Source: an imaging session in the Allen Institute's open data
# A drop of water reshuffles inhibition in the visual cortex of a mouse that has stopped working

Seventeen minutes into a lesson, this mouse all but gave up. It sat still and let the patterns on the screen go by. The training rig answered every ten misses in a row with a free drop of water, and so ran an unplanned experiment: 21 times, about two minutes apart, it roused a resting animal while 677 inhibitory neurons in its primary visual cortex were being watched.

Between drops, these neurons pulsed together in short bouts at 3.7 cycles per second. A drop set the mouse moving and, for about half a minute, damped the rhythm, excited half of the cells and suppressed a smaller group lying mostly near the brain's surface. A mostly deeper group reported the grating changes about equally well in both states. The largest event of the hour came at the very end, when the grating was taken away.

## The circuit and the lesson

Inhibitory interneurons control when and where cortical excitatory cells can fire. From other work, parvalbumin (PV) cells mainly inhibit cell bodies, somatostatin (SST) cells inhibit dendrites, VIP cells inhibit other interneurons, and neurogliaform cells spread slow inhibition through the top layers. Here all of these classes could carry the calcium indicator jGCaMP8s. No marker told them apart, so every cell-type assignment below is a guess.

The cells lay at eight depths from 44 to 313 µm, in a column 400 µm wide, from layer 1 to roughly the top of layer 4. Each was sampled 10.7 times a second, and because pairs of depths were scanned in turn, the column as a whole was sampled four times as often. Activity is given as fluorescence above a cell's baseline, and a change of one "point" is 1% of that baseline. Timing relative to the screen is good to about a tenth of a second.

The mouse, an adult female, was at an early stage of learning to detect visual change. A stationary grating stayed on the screen and switched between vertical and horizontal 315 times, typically every 9 seconds. A prompt lick earned water, and free drops arrived together with a change. In the first 17 minutes she caught 26 of 54 changes (48%, against about 21% expected from her licking at other times). Afterwards she caught 13 of 233. Water briefly revived her: she caught 12 of 64 changes within 30 seconds of a drink, and only 1 of 164 beyond that.

## One drop swaps two sets of interneurons

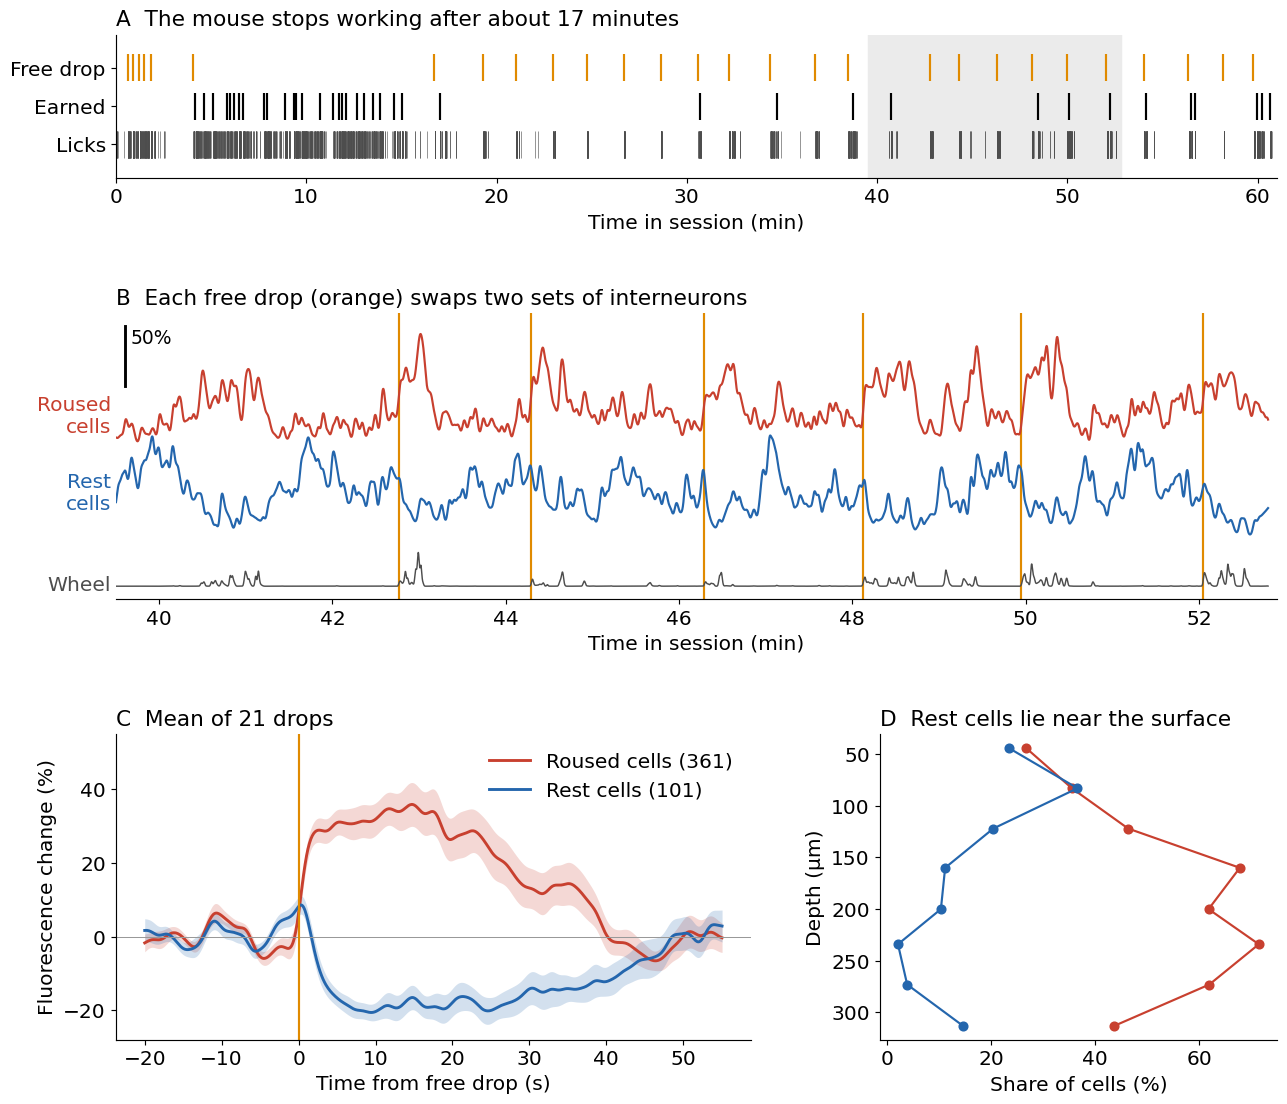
From 5 to 25 seconds after a free drop, 361 cells (53%) were more active than before it, by a median of 26 points. I call these roused cells. Another 101 (15%) were less active, by 16 points. I call these rest cells. The names mark the two ends of a continuum, but a cell's place on it was stable: responses to the first ten and last eleven drops correlated at 0.88. A stricter test against shifted drop times kept 335 roused and 60 rest cells.

The swap outlasted the drink. The first bout of licking ended after about 5 seconds and stray licks after about 16, yet roused cells stayed above half their peak until 27 seconds and rest cells stayed down until 41. Further earned water prolonged some episodes. After the 12 drops with none, the two times were 25 and 29 seconds.

The two sets were layered. Rest cells made up 27% of interneurons in the three shallowest planes and 7% below, falling from 37% at 83 µm to 2% at 234 µm before returning to about 15% in the deepest plane. Roused cells made up 62–71% of each plane from 160 to 273 µm. The suppression was not a product of subtracting background light, since 88% of rest cells dimmed in the raw signal while the tissue around them brightened slightly.

Cells also joined in a repeatable order. With the response to the accompanying grating change set aside, 54% of roused cells were halfway up within 0.7 seconds, about when the mouse began to move and lick, while 20% took more than 2 seconds. The order held across alternate drops (rank correlation 0.64), and visually driven cells tended to come first. Rest cells took about 2.5 seconds to fall halfway, a figure that includes the slow decay of calcium.

Movement accounts for much of this, and more for one set than the other. The mouse shuffled on her wheel for about half a minute after a drop, as long as the roused cells stayed up. In moments when she paused, roused cells lost about two thirds of their elevation, whereas rest cells kept about 85% of their suppression. Movement long after any water, about 80 seconds of it in all, produced much the same pattern across cells (correlation 0.9). At matched speed it gave roused cells about 90% of the elevation they showed after a drop, but rest cells only about half of their suppression. Roused cells thus largely followed movement, while rest cells followed a state that persisted through the pauses. The swap is best read as arousal, and need not be a signal of reward as such.

The probable mechanism is a neuromodulator acting with opposite signs on different cells. Bugeon and colleagues (Nature, 2022) found that interneuron subtypes favouring active states express more excitatory acetylcholine receptors, while those favouring rest express more inhibitory ones. Reward is also known to recruit VIP cells across the cortex (Szadai and colleagues, eLife, 2022). Many roused cells may be VIP or SST cells. Given their depth, rest cells could include the neurogliaform and layer 1 VIP subtypes that Bugeon found to prefer rest, along with PV basket cells.

## At rest, inhibition beats at 3.7 Hz

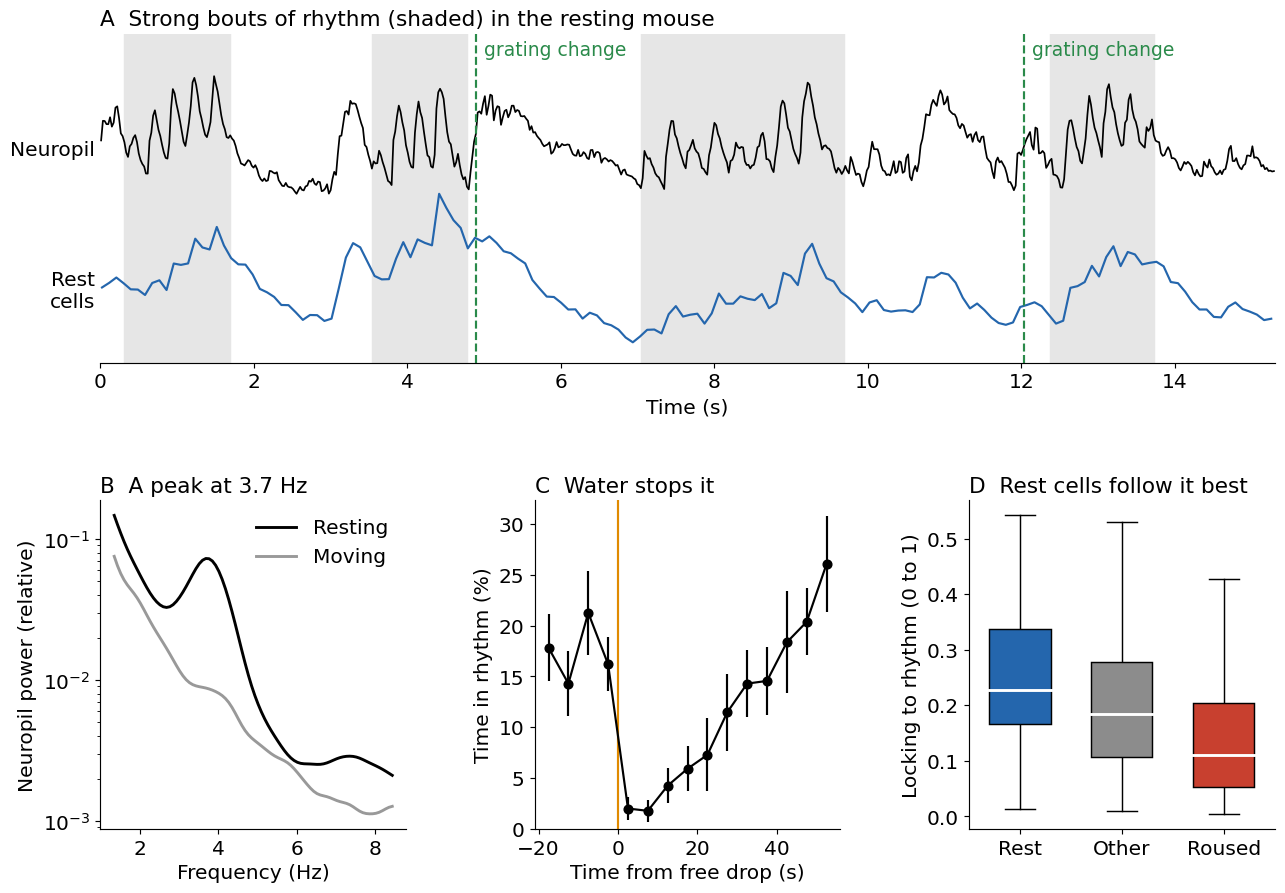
The resting circuit oscillated. The rhythm was clearest in the neuropil, the mesh of inhibitory axons and dendrites between cell bodies. There were 446 bouts, with a median length of 1.0 second, or about four beats. Nine in ten ran between 3.4 and 4.0 Hz. Bouts filled 22% of resting time (14–30% with stricter or looser definitions), against 7% of the first 17 minutes. Power at this frequency was eight times greater at rest than during movement.

A drop cut the time spent in rhythm from 17% to 4% over the next 20 seconds. The rhythm then crept back, regaining its former level after about 40 seconds, much as the rest cells did.

Cell bodies took part too. Even with all the surrounding neuropil signal subtracted, 76% of cells beat in step with the rhythm measured at other depths. This included 98% of rest cells and 63% of roused cells, and rest cells were locked twice as tightly (0.23 against 0.11, where 1 is perfect). Over the course of a spontaneous bout, rest cells climbed by 7 points while roused cells, apart from the strongly visual ones, sank by 4. The cells that water suppresses are thus the ones that the rhythm recruits most. Bugeon likewise found that subtypes favouring rest lock best to resting oscillations.

The column beat almost as one. Among the most tightly locked cells, nine in ten peaked within about 50 ms of each other in a 270 ms cycle. The neuropil peaked first at 200–234 µm, about 7 ms ahead of the two deepest planes and 16 ms ahead of the shallowest. Breathing, which was not recorded, could move the brain at a similar rate. But a shift of focus should brighten some cells and dim others, and here nearly all the locked cells brightened together.

This is very likely the alpha-like 3–5 Hz rhythm of mouse visual cortex, which other work ties to a loop with the visual thalamus (Nestvogel and McCormick, Neuron, 2022). If so, each thalamic volley is met by a pulse of inhibition throughout the upper layers. The small lags do not reveal where the drive enters, since they could also reflect how fast calcium rises in different cells.

## Ignored changes still reach the deep interneurons

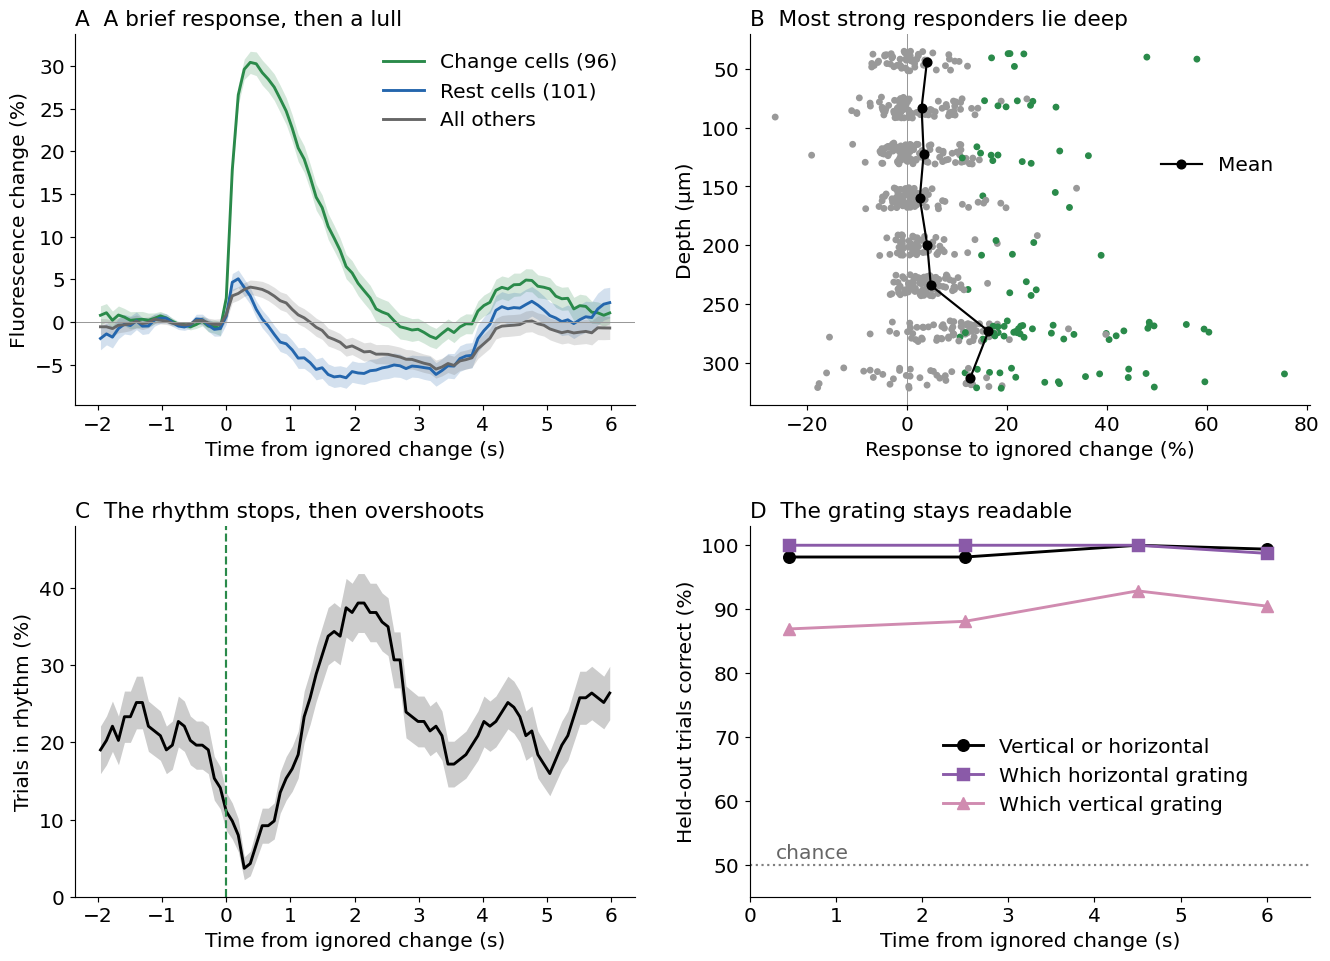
The mouse ignored 163 changes that came late in the session and more than 30 seconds after any water. Her interneurons registered them: 49% were excited and 14% suppressed within the first 0.8 seconds. The response was concentrated, with a tenth of the cells supplying 46% of the total increase.

The 96 strongest responders, which I call change cells, rose by 30 points within about 0.4 seconds and had fallen halfway back by 1.3 seconds. They were defined by a response above half a standard deviation of their own activity, and about half of them were also roused cells. Their prevalence jumped with depth, from 7% of cells down to 234 µm to 37% in the two planes below. The average response jumped with it, from 4 to 15 points. Proximity to the thalamic input in layer 4 is the likely reason.

State made surprisingly little difference to the strong responders. Those picked on half of the ignored changes rose by 35 points on the other half, and by 31 points on changes missed soon after water. They rose by 44 on caught changes, which include licking and reward, although the response was already about a quarter larger before the first lick. Rest cells were more sensitive to state, rising by 2 points on ignored changes and by 9 soon after water.

Change cells also responded equally whether or not the rhythm was running just beforehand (27 points on average in both cases). The rhythm has been reported to reduce visual responsiveness (Einstein and colleagues, Journal of Neuroscience, 2017), but here the change itself cut the rhythm short. Whatever failed when this mouse stopped working, the visual drive to these interneurons survived.

**Changes interrupted the rhythm, and it rebounded.** Its prevalence fell from 20% to 8% just after a change, then overshot to 36% at around 2 seconds. The overshoot fell in a lull: between 2 and 3.5 seconds, 51% of cells were below their earlier level. The population dipped by 3.7 points, more than at randomly chosen times, and both overshoot and lull persisted on trials when the wheel stayed still.

One plausible sequence is that visual input briefly breaks up the thalamic rhythm, and that the loop rebounds into oscillation as the input adapts. Two things complicate this. The lull overlaps with an orientation bias, so activity fell by 9 points after switches to vertical but rose by 2 after switches to horizontal. The lull also ended abruptly at 4 seconds, which might reflect an unrecorded event in the rig.

**The interneurons kept signalling the grating while it stayed on.** On held-out ignored changes, their joint activity gave the orientation correctly 98% of the time. A readout trained during the working period did just as well at rest, so the code had changed little. Horizontal gratings were favoured: during steady viewing, 259 cells preferred horizontal and only 39 preferred vertical.

The population also distinguished gratings of the same orientation that were turned by 180°, which presumably differ only in where the light and dark bars fall. It separated the two horizontal gratings on 99–100% of trials and the two vertical ones on 87–93%. When a grating had been on for 13–15 seconds, all four could still be identified 97% of the time. Interneurons are usually described as broadly tuned, pooling their excitatory neighbours. A pool drawn from one small patch of the visual field would nonetheless differ according to which bar or edge covers that patch. That could explain both the sensitivity to position and some of the horizontal bias.

## Spontaneous surges spread more evenly than visual responses

During 12.5 minutes of rest in front of an unchanging grating, the population produced 179 slow surges, about 14 a minute, each about 1.4 seconds wide. They averaged 17 points across all cells, and 79% of cells rose in a typical surge. The average change evoked only 6 points, but that gap arises largely because surges were picked by their size: peaks that followed a change, picked in the same way, averaged 16. The clearer difference lay in how activity was shared. The top tenth of cells supplied 21% of the increase in surges, against 29% in those peaks.

How strongly a cell joined the surges said little about how it answered a change (correlation 0.2–0.3), and single events of the two kinds could be told apart 99% of the time. Only 16% of surges came with a twitch of the wheel, compared with 11% of random moments. Movements of the face and eyes remain possible causes.

Resting activity had more in common with the response to water. Its strongest pattern, with 25% of the variance, was a shared rise and fall. The second, with 10%, set rest cells against roused cells and matched the response to a drop with a correlation of 0.83. Only the third, with 5%, resembled the response to a change (0.53). A drop thus pushes the circuit far along an axis on which it already wanders. Small fluctuations in the same neuromodulatory input would be the simplest explanation.

## Most of the network surged when the grating vanished

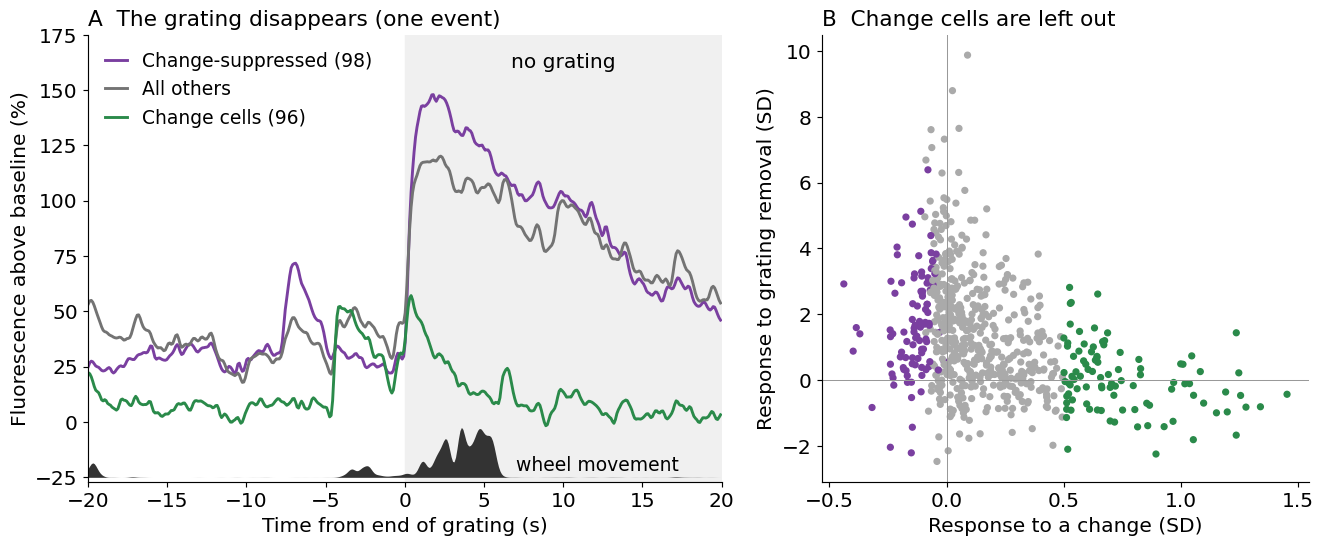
After an hour of continuous gratings, the stimulus ended, presumably leaving a blank screen, and imaging ran for 20 seconds more. Most of the network surged within half a second. Mean activity went from 33% above baseline in the preceding 20 seconds to 78%, and 209 cells (31%) reached their highest sustained level of the session. Even the rest cells joined in, with 82% of them rising.

The change cells largely stayed out. They rose for a few seconds and then settled at 8% above baseline, close to the 10% they had held before the last change. The 98 cells that changes had suppressed rose by 63 points. Across all cells, the stronger the response to a change, the weaker the response to removal (rank correlation −0.41).

This happened once, about 4 seconds after an earned reward, and the mouse moved for several seconds. That may account for a good part of it, since her most vigorous bout of movement after water took the population to 61% for 20 seconds with the grating still on. However, the final surge began before her main movement and outlasted it. The change-suppressed cells also averaged 95% above baseline here, against 30% when she moved in front of a grating and 63% in their best earlier 20 seconds. Against a simple preference for blank screens, the 20 seconds before the first grating showed only ordinary overall activity (19%), although cells were ranked in a similar way. The surge probably needs arousal, a rebound from long stimulation, or both.

Other work shows that high-contrast drifting gratings drive SST cells and suppress many VIP cells, and that the two classes inhibit each other (Millman and colleagues, eLife, 2020). My guess is that the surge includes VIP cells freed from such suppression, although the surging cells are probably too numerous to be VIP cells alone. The change cells as a group are unlikely to have been holding them down, because they were nearly quiet in front of the steady grating and rose just as the surge began.

## What this session adds

In this one mouse, inhibition in visual cortex had at least two separable controls. Arousal and the movement that came with it shifted activity, for tens of seconds at a time, from a mostly shallow set of cells tied to a 3.7 Hz rhythm to a larger set in the middle depths. Vision drove a mostly deeper set whose response depended little on that shift. The connections and transmitters proposed here were not measured, and arousal was inferred from licking, movement and the rhythm, without a record of the pupil. The sharpest predictions concern identity: rest cells should prove rich in inhibitory acetylcholine receptors, and the deep change cells should be mostly PV or SST cells, the classes that gratings most consistently excite.

